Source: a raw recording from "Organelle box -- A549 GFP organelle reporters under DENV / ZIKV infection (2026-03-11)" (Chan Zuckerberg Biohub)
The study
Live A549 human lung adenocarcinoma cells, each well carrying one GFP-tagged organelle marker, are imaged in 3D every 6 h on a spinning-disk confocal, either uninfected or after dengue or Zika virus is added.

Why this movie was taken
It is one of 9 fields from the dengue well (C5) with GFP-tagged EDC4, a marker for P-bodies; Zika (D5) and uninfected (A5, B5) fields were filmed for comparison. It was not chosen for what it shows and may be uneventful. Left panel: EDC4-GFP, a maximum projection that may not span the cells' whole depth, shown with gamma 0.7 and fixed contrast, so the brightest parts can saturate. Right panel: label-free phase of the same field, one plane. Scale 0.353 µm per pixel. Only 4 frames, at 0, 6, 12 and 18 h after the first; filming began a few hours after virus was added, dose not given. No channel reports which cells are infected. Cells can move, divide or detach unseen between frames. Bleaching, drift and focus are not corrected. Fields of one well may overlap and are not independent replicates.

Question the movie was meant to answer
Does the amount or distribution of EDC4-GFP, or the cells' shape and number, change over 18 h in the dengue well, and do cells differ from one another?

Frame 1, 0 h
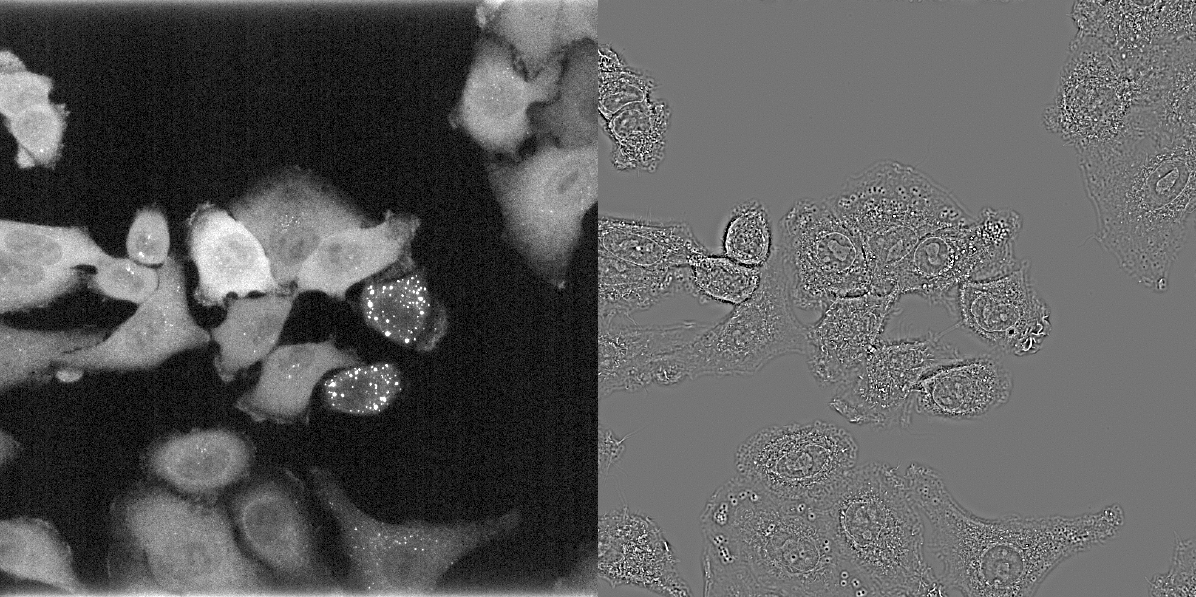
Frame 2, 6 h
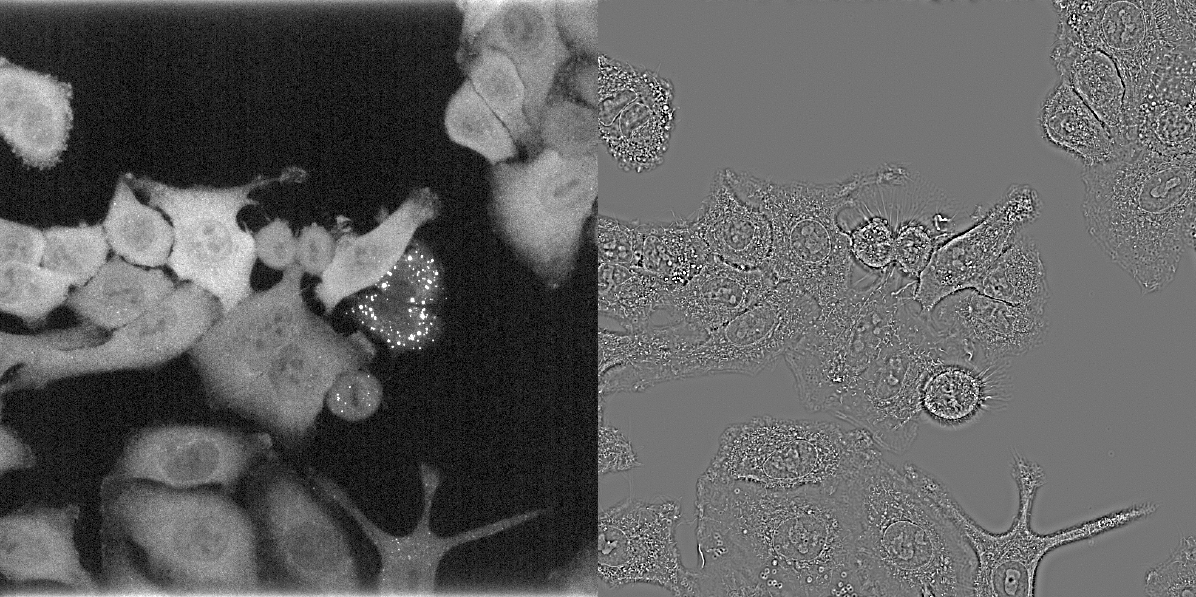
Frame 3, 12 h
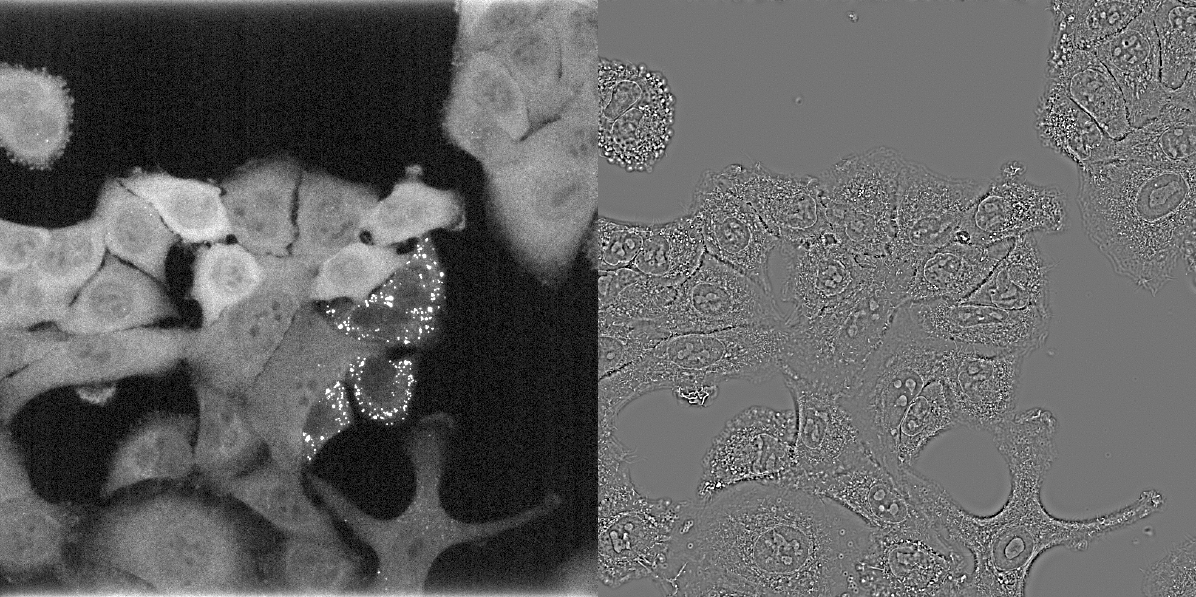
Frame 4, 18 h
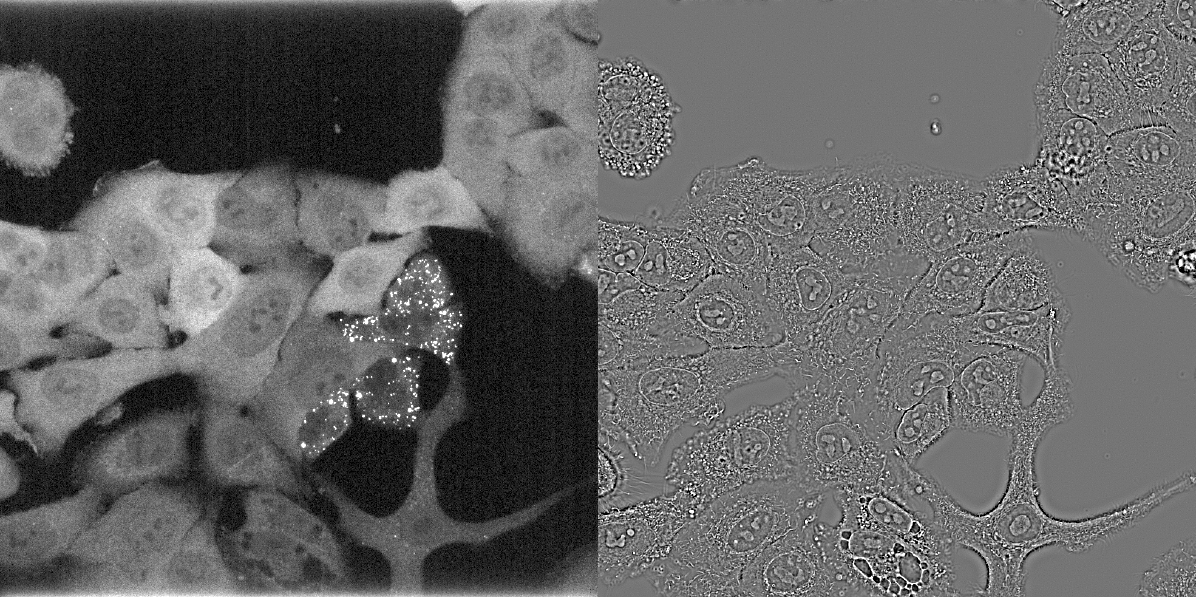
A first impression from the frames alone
The diffuse cells carry nucleoplasmic GFP that spares nucleoli, so they may not hold the same EDC4-GFP product as the foci-rich cells. In the frames, nuclei of most diffuse cells are only slightly dimmer than their cytoplasm. From 12 h they show dark nucleolus-shaped holes, which cytoplasm above or below the nucleus would not easily produce. The foci-rich cells instead have a dim cytoplasm and dim nuclei. Full-length EDC4 plus GFP is too large to diffuse passively into nuclei, although a nuclear pool has been discussed for this protein. My inference is that the diffuse cells may carry a cleaved, truncated or misintegrated GFP product, and that the few foci-rich cells report P-bodies properly. The 'dispersed versus condensed EDC4' contrast would then be a reporter-genotype difference. The rival reading is a real nuclear EDC4 pool in cells with few P-bodies.

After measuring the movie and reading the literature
Most reporter cells have GFP in the nucleus
In a cell line meant to light up P-bodies, most cells glow evenly in cytoplasm and nucleus (sparing the nucleoli) while a few show bright dots and a dimmer nucleus; uninfected wells look the same, so this is probably a property of the reporter cells, and whether the two kinds carry different GFP products cannot be told from these movies.

The deciding tests could not be run: nothing here identifies the GFP product, and there are no single z planes. What follows separates what is seen from what is guessed.

EDC4 is a scaffold of cytoplasmic P-bodies, so a faithful EDC4-GFP line should show cytoplasmic dots. In this field only two to four cells at a time do; the others are filled almost evenly with green, nucleus included.

Seen. A maximum projection can place cytoplasm over a nucleus, so nucleoli were located in phase, without GFP, and GFP was compared there. It dips beyond chance in 36 of 41 diffuse nuclei, by 10-18 %. A cytoplasmic cap would cover nucleoli and nucleoplasm alike, so fluorescence is in the nucleoplasm. Diffuse nuclei outshine the brightest foci-rich nucleus of their frame in 40 of 41 cases, and 58 of 59 with two uninfected fields. The observation stands, although the holes are there from 0 h.

Five of five other movies, three of them uninfected, show the same diffuse majority, and two uninfected fields contain foci-rich cells with dim nuclei. Dengue is not needed. In one uninfected field the nucleolar test failed (4/12 and 1/5).

Against a difference in kind. As a fraction, the nucleolar dip is the same in both classes (15 against 13 %, p 0.6). Foci-rich nuclei appear to hold the same sort of signal at about 40 % of the level. Nucleus-to-cytoplasm ratios overlap at 18 h and intermediate cells exist.

Untested. I still rank a mixed reporter population first, at about 50 %. Foci-rich cells contain less total signal, 0.20-0.30 against 0.31-0.73, though saturation makes the former a lower bound. One rounded foci-bearing cell with few foci left has a diffuse level of 0.24, against 0.40-0.42 in two rounded diffuse cells. Full-length EDC4 forced into nuclei usually makes dots (PMC9987799), and GFP-EDC4 lacking its C terminus makes no P-bodies (PMC5840268). A genuine nuclear EDC4 pool (25 %) fits the equal dip and published nuclear EDC4 in HeLa and U2OS. Background shared by all cells (20 %) explains at most about 40 % of the diffuse signal unless it differs between clones. Cell thickness was not measured.

The nearest opened paper, PMC5840268, already reports nuclear EDC4; only the make-up of this line is left as new. The practical message is modest: in these six movies, dispersed against condensed EDC4 should not be read as infection biology until the tagged product is verified by blot of sorted cells, junction sequencing and single planes.

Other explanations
1. The same full-length EDC4-GFP, with a genuine nuclear pool larger in P-body-poor cells (about 25 %). For: equal fractional dip in both classes; intermediates; EDC4 in nuclear and chromatin fractions of HeLa and an example U2OS cell with nuclear GFP-EDC4 (PMC5840268); a bipartite NLS, and NBDY makes NLS-EDC4 diffuse in 59 % of cells (PMC9987799). Against: higher total in diffuse cells (lower bound for the foci-rich); a pool near cytoplasmic level in most cells.

2. Autofluorescence or tag-fragment background shared by all cells, i.e. most cells effectively untagged (about 20 %, raised after). For: equal fractional dip suggests one common diffuse component; 'weak organelles' label. Against: foci-rich nuclei are 2-3x dimmer, so a uniform background explains at most about 40 % of the diffuse signal; a flat dim lamella is only 0.03-0.05 above blank (thin, weak bound). A background that differs between clones is not excluded.

3. Projection, haze or thickness alone (<5 %). Raises N/C and could create it, but not phase-matched nucleolar dips. Thickness may contribute to the brightness gap between classes; it was not measured.

4. Dengue effect (<3 %): three uninfected fields show the same.

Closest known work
Nearest: PMC5840268 (opened). EDC4 in nuclear and chromatin fractions of HeLa, an example U2OS cell with nuclear GFP-EDC4, and C-terminally deleted GFP-EDC4 that forms no P-bodies. Same: nuclear EDC4 signal, and truncation can abolish foci. Differs: other cells and expressed constructs; its figures were not seen. Left as new: only the description of this A549 line as a diffuse, nucleus-filled majority with a foci-rich minority.

PMC9987799 (passages opened): EDC4 has an NLS; forced nuclear EDC4 forms dots, diffuse with NBDY; endogenous EDC4 stays cytoplasmic under leptomycin B. Transfected HEp-2 cells.

PMC12346671 (passages opened): random integration and false-positive cells in knock-in pools. Different gene and design.

PMC11037917 (passages opened): split-mNeonGreen parental lines can be heterogeneous. Not shown to apply here.

PMC5316971 (not opened, abstract opening): DDX6, another P-body protein, is commonly nuclear in human cells.

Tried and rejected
- N/C alone: rejected as evidence; projection and haze inflate it and the classes overlap at 18 h.
- 'Only diffuse cells spare nucleoli': rejected, fractional dip equal in both classes.
- 'Holes from 12 h': rejected, present at 0 h.
- uninfected1_4: fails the dip test (4/12 and 1/5).
- Dim lamella as autofluorescence standard: weak bound only; the fixed boxes in a check drifted off that cell in later frames.
- Small spots in diffuse cells as P-bodies: inconclusive; negative control peaks are as many or more in most frames, so the raw spot decline in a check is not used.
- One late search was refused because the limit was spent.
- 'Artefact' as novelty label is an inference: reporter mixture plus background together about 70 %.

